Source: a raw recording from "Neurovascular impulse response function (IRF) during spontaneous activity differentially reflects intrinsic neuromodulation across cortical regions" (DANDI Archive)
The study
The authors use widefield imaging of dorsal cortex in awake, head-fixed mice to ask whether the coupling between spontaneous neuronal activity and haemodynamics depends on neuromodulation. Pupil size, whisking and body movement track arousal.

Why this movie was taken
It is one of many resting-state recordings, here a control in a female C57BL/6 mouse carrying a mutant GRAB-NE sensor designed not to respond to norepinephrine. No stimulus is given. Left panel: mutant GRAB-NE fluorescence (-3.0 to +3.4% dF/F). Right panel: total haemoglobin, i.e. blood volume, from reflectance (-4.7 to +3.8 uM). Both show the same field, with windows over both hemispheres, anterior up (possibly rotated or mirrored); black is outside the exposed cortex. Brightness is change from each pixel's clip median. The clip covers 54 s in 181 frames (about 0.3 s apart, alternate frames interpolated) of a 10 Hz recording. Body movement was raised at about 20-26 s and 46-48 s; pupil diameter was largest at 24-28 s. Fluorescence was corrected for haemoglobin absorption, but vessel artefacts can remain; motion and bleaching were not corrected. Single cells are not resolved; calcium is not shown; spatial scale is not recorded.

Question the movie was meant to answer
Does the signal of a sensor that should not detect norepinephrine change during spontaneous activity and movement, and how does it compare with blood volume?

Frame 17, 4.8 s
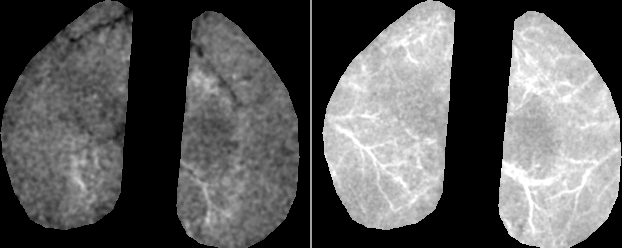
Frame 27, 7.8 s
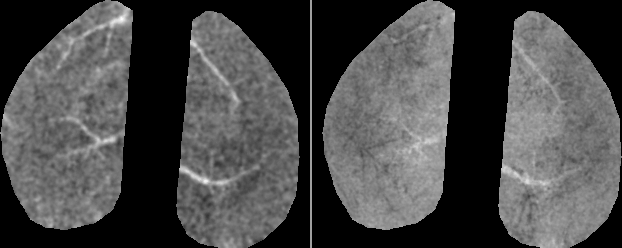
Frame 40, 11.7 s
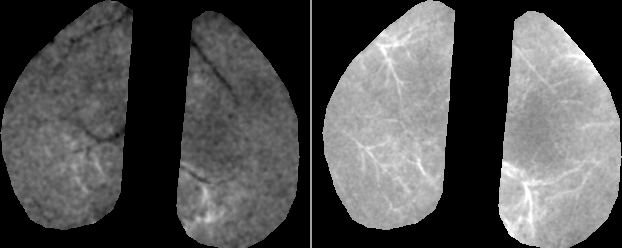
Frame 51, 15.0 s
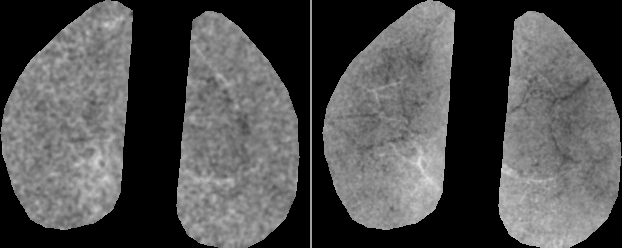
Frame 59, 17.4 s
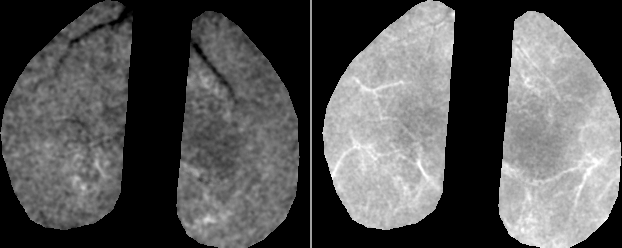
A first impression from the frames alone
Venous signal of the norepinephrine-blind sensor flips sign with flow history and is not fixed by vein blood volume. Seen: all four sign combinations of sensor and haemoglobin occur in the same vessels. At 1.5 s the sensor is negative while the posterior vein still holds raised haemoglobin. At 7.5-7.8 and 47.7 s both are raised. At 27.3 s the anterior vein is positive in the sensor while venous haemoglobin is low. At 54.0 s both are negative. Negative veins accompany refilling after low flow (10.8, 17.4, 36.9, 54.0 s), and positive veins follow high flow (19.2, 38.4 s). Established: venous oxygenation falls after low flow and rises after high flow, and oxy- and deoxyhaemoglobin absorb differently at excitation and emission wavelengths. Inference: a second variable, probably venous oxygenation, leaks through the haemoglobin correction. The residual could be an unintended venous oxygenation readout, and a flow-dependent contaminant that trails arterial filling by about 2 s and could pass for a slow transmitter response in working sensors.

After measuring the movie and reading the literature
Veins flicker in a norepinephrine-blind sensor
In four recordings from three mice carrying a sensor built not to detect norepinephrine, large vein-like surface vessels still brightened and darkened, not in step with their own blood volume but about one second after blood volume changed in the surrounding cortex; imperfectly corrected blood oxygen would do this, but oxygen was not measured.

Oxygenation, the proposed cause, could not be tested: the movies give only total haemoglobin and corrected fluorescence. What is seen is a vein signal in a sensor that should not respond to norepinephrine.

In the main movie four traced veins brighten and darken by about 1-2% against their flanks, in step with one another (r 0.74-0.93). All four combinations of sensor and blood-volume sign occur in three of four veins, and the events the first reader named hold in all four veins except at 17.4 s, when three are dark. The signs are relative to the clip median.

The signal does not simply follow vein volume: zero-lag correlation is -0.04 to 0.39 and changes sign between movies. Displacement exists, clearly in the haemoglobin panel, but predicts the sensor poorly, and the lag remains without the main movement period.

The recent history of blood volume in surrounding cortex predicts it better. In four of four mutant-sensor movies, from three mice, veins are brightest 0.6-1.2 s after tissue volume; three of four exceed the null and one equals it. Two working-sensor movies have the same direction, one at and one under the null. Tissue history adds predictive power over lagged vein volume and displacement in four of four mutant movies. Against this, when each vein's absolute volume enters the model the gain in the main movie is small (0.12, p 0.04), and vein volume with its own lags does well alone (0.27-0.52).

The effect favours late vessels. Among 99 segments chosen from haemoglobin alone, those with later, vein-like timing carry more sensor fluctuation in four of four movies; the late-early group difference reaches p < 0.05 in three. Vessel identity is inferred and caliber was not controlled.

Veins gain oxygen with little volume change after inflow; that is established. The best reading, about 60%, is that venous oxygenation leaks through a correction using fixed pathlengths. Since sensor and haemoglobin maps share reflectance channels, the correction or its timing could contribute to the shape; delayed vein volume is the main rival. The lag is nearer 1 s than 2 s, and imitation of a slow transmitter response was not shown.

The nearest paper, PMC5003860, gives the venous physiology and notes minor vessel artefacts after correction. New here is only the sign changes, lag and late-vessel bias of the residue in a ligand-blind sensor. The source paper could not be found and may show it. The deciding test is to regress vein residue on separate oxy- and deoxyhaemoglobin in the raw recordings, and to repeat it in GFP mice.

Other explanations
1. Delayed or non-linear vein blood volume, no oxygenation needed. For: vein HbT with lags gives R2 0.27-0.52. Against: zero-lag r differs in sign between movies (0.17, 0.30, -0.08, -0.27); tissue history adds in 4 of 4. About 17%.
2. Brain displacement. For: bipolar HbT vein edges at 20-27 s; antisymmetric HbT power; body movement v vein contrast r 0.25-0.57; midline is known for it. Against: symmetric sensor profiles, displacement-only R2 -0.55, 0.21, 0.12, 0.16, pattern outside 19-29 s. About 8% as main cause; it contributes during movement.
3. Correction or sampling artefact: sequential-channel timing, shared reflectance noise, aliased heartbeat or breathing. For: derivative-like weights; 0.6 s snapshots; 20-34 crossings in 54 s. Against: artery-like segments with similar HbT fluctuation show less sensor fluctuation. About 9%.
4. Flow-dependent light scattering in venous blood. Not testable here. About 5%.
5. True ligand response. Against: mutant sensor, vessel-restricted, flips within 1-2 s. About 1%.

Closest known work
PMC5003860 (opened; 2016): nearest. Same: veins show large HbR change with minimal HbT change in hyperaemia; correction relies on estimated pathlengths and leaves minor vessel artefacts. Left as new: the vein residue's sign changes, its lag to tissue HbT and its vein-over-artery bias in a ligand-blind sensor.
PMC12119086 (opened): GFP and GRAB sensors, including widefield GRAB-NE1m, show haemodynamic occlusion, with oxygenation named among causes. No vein-specific residue after two-wavelength correction in passages read.
PMC11177117 (opened): similar correction; vein residue not described in passages read.
PMC10592480 (opened): judges correction by removal of vessel-like artefacts and warns of midline movement residue; jRGECO1a.
PMC7647397 (opened): simulates reduced fluorescence under surface vessels; static.
PMC11931294 (opened): locomotion causes early HbT decrease in large draining veins, resembling the dark midline veins near 24 s; haemoglobin only.

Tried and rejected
- Processing: interpolated frames dropped; under 0.1% of pixels saturated. Clip-median subtraction sets the zero, so sign counts depend on it; correlations and lags do not. Each clip is 54 s of a 10-min recording, not chosen by me; 0.6 s snapshots could alias fast signals (vein autocorrelation 0.64 at 0.6 s, 0.25 at 1.2 s) and set the lag resolution. The authors' correction could itself produce the residue; that is the favoured reading.
- First alignment script failed; 322 px offset then gave full mask overlap.
- Artery-like mask in a check was partly chosen by low sensor fluctuation, hence circular; replaced by HbT-only segments.
- Strong p values of a check used a weak base model; repeated in checks.
- Off-vessel masks: SD 0.04-0.10 v 0.38-0.41, no positive lag except one at +0.26; their negative lags probably come from vein light in their surround, so they test size better than timing.
- Surround subtraction as cause: in 4 of 4 mutant movies the core exceeds far tissue at +0.6 and +1.2 s, but core lags are weak (0.20-0.46). My earlier statement of 0.29-0.46 was wrong.
- Slow-transmitter mimic: not shown. Far-tissue signal v vein contrast peaks at 0.24-0.55 near +0.6 s and follows body movement at 0.37-0.46 in mutants.

